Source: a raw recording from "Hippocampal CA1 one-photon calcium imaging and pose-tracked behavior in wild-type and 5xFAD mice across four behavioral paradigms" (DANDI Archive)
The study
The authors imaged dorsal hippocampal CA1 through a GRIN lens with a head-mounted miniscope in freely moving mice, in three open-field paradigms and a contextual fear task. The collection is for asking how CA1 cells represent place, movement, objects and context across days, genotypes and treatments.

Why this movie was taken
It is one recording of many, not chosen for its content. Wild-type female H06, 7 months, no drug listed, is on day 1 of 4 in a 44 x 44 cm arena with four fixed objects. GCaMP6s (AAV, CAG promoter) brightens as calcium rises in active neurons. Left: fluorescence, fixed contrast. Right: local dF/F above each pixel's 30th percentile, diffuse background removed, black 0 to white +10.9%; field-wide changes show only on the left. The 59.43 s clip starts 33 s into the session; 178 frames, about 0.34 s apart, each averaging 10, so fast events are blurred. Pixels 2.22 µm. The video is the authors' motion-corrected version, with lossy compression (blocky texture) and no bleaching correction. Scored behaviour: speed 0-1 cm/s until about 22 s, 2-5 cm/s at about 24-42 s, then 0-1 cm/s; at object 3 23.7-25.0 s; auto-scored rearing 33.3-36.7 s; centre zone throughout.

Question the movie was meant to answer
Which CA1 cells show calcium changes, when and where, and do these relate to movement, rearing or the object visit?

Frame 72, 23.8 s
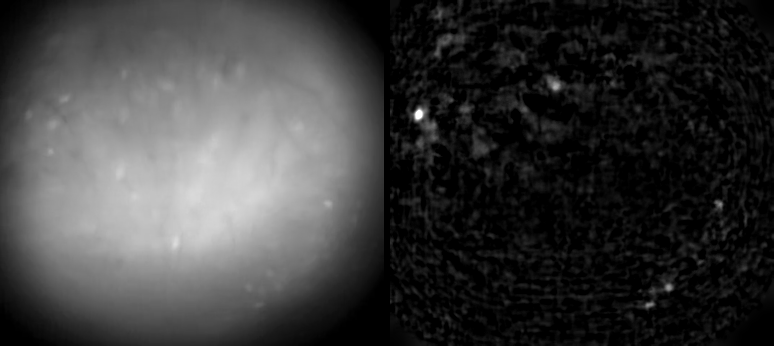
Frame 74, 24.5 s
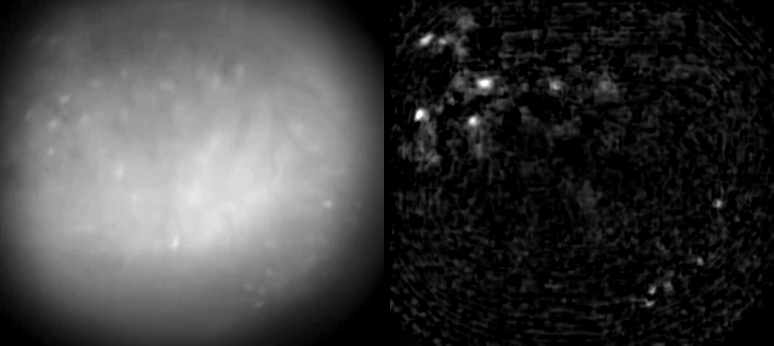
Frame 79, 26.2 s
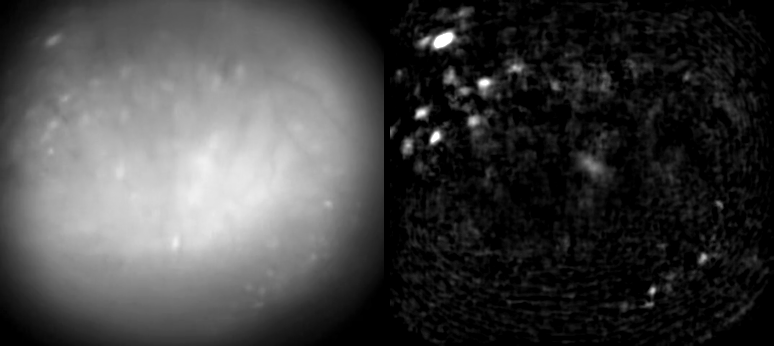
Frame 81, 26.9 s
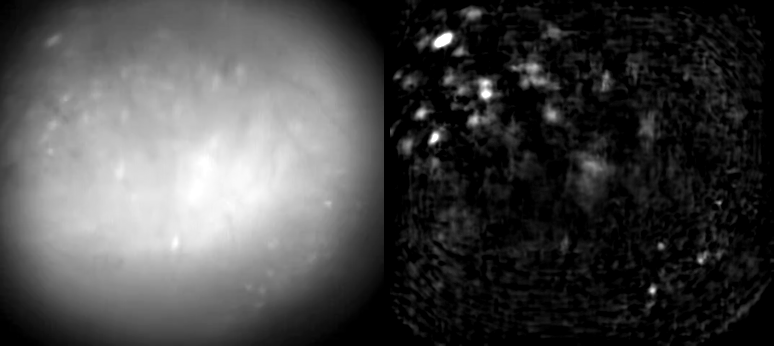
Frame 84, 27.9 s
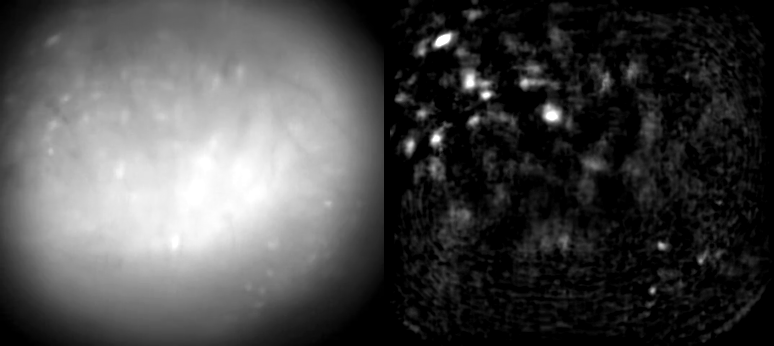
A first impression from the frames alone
A field-wide fluorescence wave rises with walking and collapses at rearing while individual somata stay active. Seen: raw brightness climbs from about 23.5 s, before most of the walking-related soma onsets, peaks near 28 s and falls steeply from about 33 s as rearing is scored. Over the fall, the compact cell, the deeper cell and the margin cell's neighbour stay bright. Diffuse and somatic signals therefore separate in both directions. Inference: the diffuse part could be neuropil input (CA3 or entorhinal axons, dendrites) that follows locomotor state and drops with rearing. Focus, brain displacement or blood volume could also contribute. Standard background removal would discard this signal, the largest in the clip.

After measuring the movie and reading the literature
Hippocampus glow rises with walking, not a wave
When this mouse began to move, the whole hippocampal field under the lens glowed about 30% brighter for several seconds and then partly dimmed while some cells stayed bright; the glow tends to follow movement in other recordings, but 9 of 11 scored rears in those recordings were brighter than the moments around them, so the idea that rearing switches it off does not hold up.

No calcium-independent channel exists here, so the origin of this light is inferred, and the rearing claim came out against the first reader.

As this mouse left a long pause, the whole imaged CA1 field brightened by about 30%, stayed bright for about six seconds and then fell. Brightness left its quiet level (120.6 ± 1.5) at 23.5 s, peaked near 158 at 28 s and fell between 33.6 and 35.6 s. It does not travel: four of four regions start together. It has two steps; the first, strongest at upper left, overlaps an object visit, and the second follows it. The fall undoes 63% of the rise. Frame averaging, resizing or compression could not create this; clipping slightly understates it.

Glow and resolved cells partly separate. While the glow fell 12.8%, 19 of 26 active spots kept more than half their local contrast, though their raw brightness fell too, by 15.3%. Slow GCaMP6s decay may contribute. That the glow precedes most cell onsets is weakly supported.

A change in illumination should scale everything alike. At the peak the background was 1.30 times baseline, pre-existing bright spots only 1.12 times; dark features scaled 1.30, which fits added glow beneath them but also a gain change. Lateral shifts and texture show no trend. More blood should dim the field (established knowledge). I infer a mostly out-of-focus calcium signal from neuropil and unresolved cells; its axonal, dendritic or somatic source is untested.

Brightness rises with speed in six of six movies, with the true alignment in the top 3 of 30 shifts in five; the sixth has impossible speeds. In the main clip the level during the scored rear, about 137, matches later bins at the same speed, so slowing suffices to explain it.

Across four other movies from three wild-type mice, 9 of 11 rears were brighter than their flanks (mean +4.4 points, 0 of 3,000 circular shifts; +3.6 after regressing out speed, p = 0.0003). Eight of 11 peaked within a second of onset, but six after speed regression. Two of the four movies are not significant alone, and H31 day 3 shows small shifts and lost contrast, so tilt or focus may contribute. The test was chosen after seeing the data.

The record describes no such signal; no source paper was found. The nearest opened paper is PMC6338468, in which striatal neuropil leads and envelops somata. CA1 mobility cells (PMC9744181) and rearing-linked theta (PMC10105745) are known. What may be new is a field-wide CA1 brightening at brief rears, which needs a static red channel and head-height tracking.

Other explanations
1. Excitation or cable gain change (about 10%). For: near-uniform, 97.5% one component, dark features scale 1.30x. Against: bright spots scale 1.02-1.14x at the peak; two regionally different steps.
2. Axial focus or brain displacement (about 15%, at least a contribution). For: movement could shift tissue; in H31 d3 fine bright features lose 5-7% contrast at rears while background gains 4-8%, with shifts of 0.15-0.25 px. Against in main: shifts at most about 0.15 px, no texture trend. Defocus mainly redistributes light (established optics).
3. Blood volume (about 5%). More blood absorbs light and should dim the field (established knowledge); dark-feature contrast barely changes. Vessel diameter not measured.
4. Simple sum of resolved cells (about 5%). Against: their summed signal peaks about 8-14 s after the glow; zero-lag r = 0.41. Unresolved out-of-focus cells remain in the best explanation.
5. Object-visit response for the first step (about 15%, not exclusive). For: overlap in time. Against: the rise starts slightly before the scored visit and the second step follows it. One visit; not separable.
6. Rearing-triggered suppression (about 5%). For: fall begins within 0.3 s of the scored rear. Against: 9 of 11 other rears go the other way.

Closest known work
Nearest: PMC6338468 (opened). Microendoscopic GCaMP6s in freely moving mice; widespread, spatially correlated striatal cholinergic neuropil beginning about 2 s before somatic events; slices attribute it largely to back-propagating spikes. Same: broad glow preceding and separable from somata. Differs: striatum, one cell type, no rearing passages seen. Left as new: CA1, relation to walking, and the brightening at rears.
PMC10105745 (opened): cites 7-12 Hz theta rising during rearing and Barth et al.'s dentate sink and stronger theta-gamma coupling in perforant-path terminal fields; dorsal hippocampal inactivation during rearing impairs memory in rats. Agrees with rear brightening, opposite to the finding. Differs: electrophysiology and optogenetics.
PMC9744181 (opened): CA1 endoscopy; most cells mobility-sensitive, more often to high mobility. Differs: single cells, background subtracted.
PMC9908073 (opened): tile-based traces not aligned with cells decode as well as cell contours. Differs: no field-wide state signal in passages read.
PMC12219470 (opened): dual-colour CA1 miniscope with static dTomato, the control needed here.
PMC8775446 (opened) and PMC12405281 (opened): passages returned report no field-wide signal.

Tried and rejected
Travelling wave: rejected, simultaneous start in 4 of 4 regions. Pure gain: disfavoured, not excluded. Lateral motion: rejected in sampled frames. Focus in main: no texture trend. Rearing drop: 2 of 11 other rears. Lag between glow and resolved cells: correlation rises monotonically to the edge of the window, so no lag is given. Bright/dark scaling at other rears is mixed and excludes neither gain nor focus there. Per-movie rear tests: H31 d1 (1 of 2, p = 0.13) and H14 (3 of 4, p = 0.05) are not significant alone; H32 (2 of 2) and H31 d3 (3 of 3) are; after speed regression only H32 is. H14 speeds are unreliable, two of its rears lie in each other's flanks, and its last has only an earlier flank. The rear test was chosen after seeing the traces. Genotype, drug and GFP control: not tested.

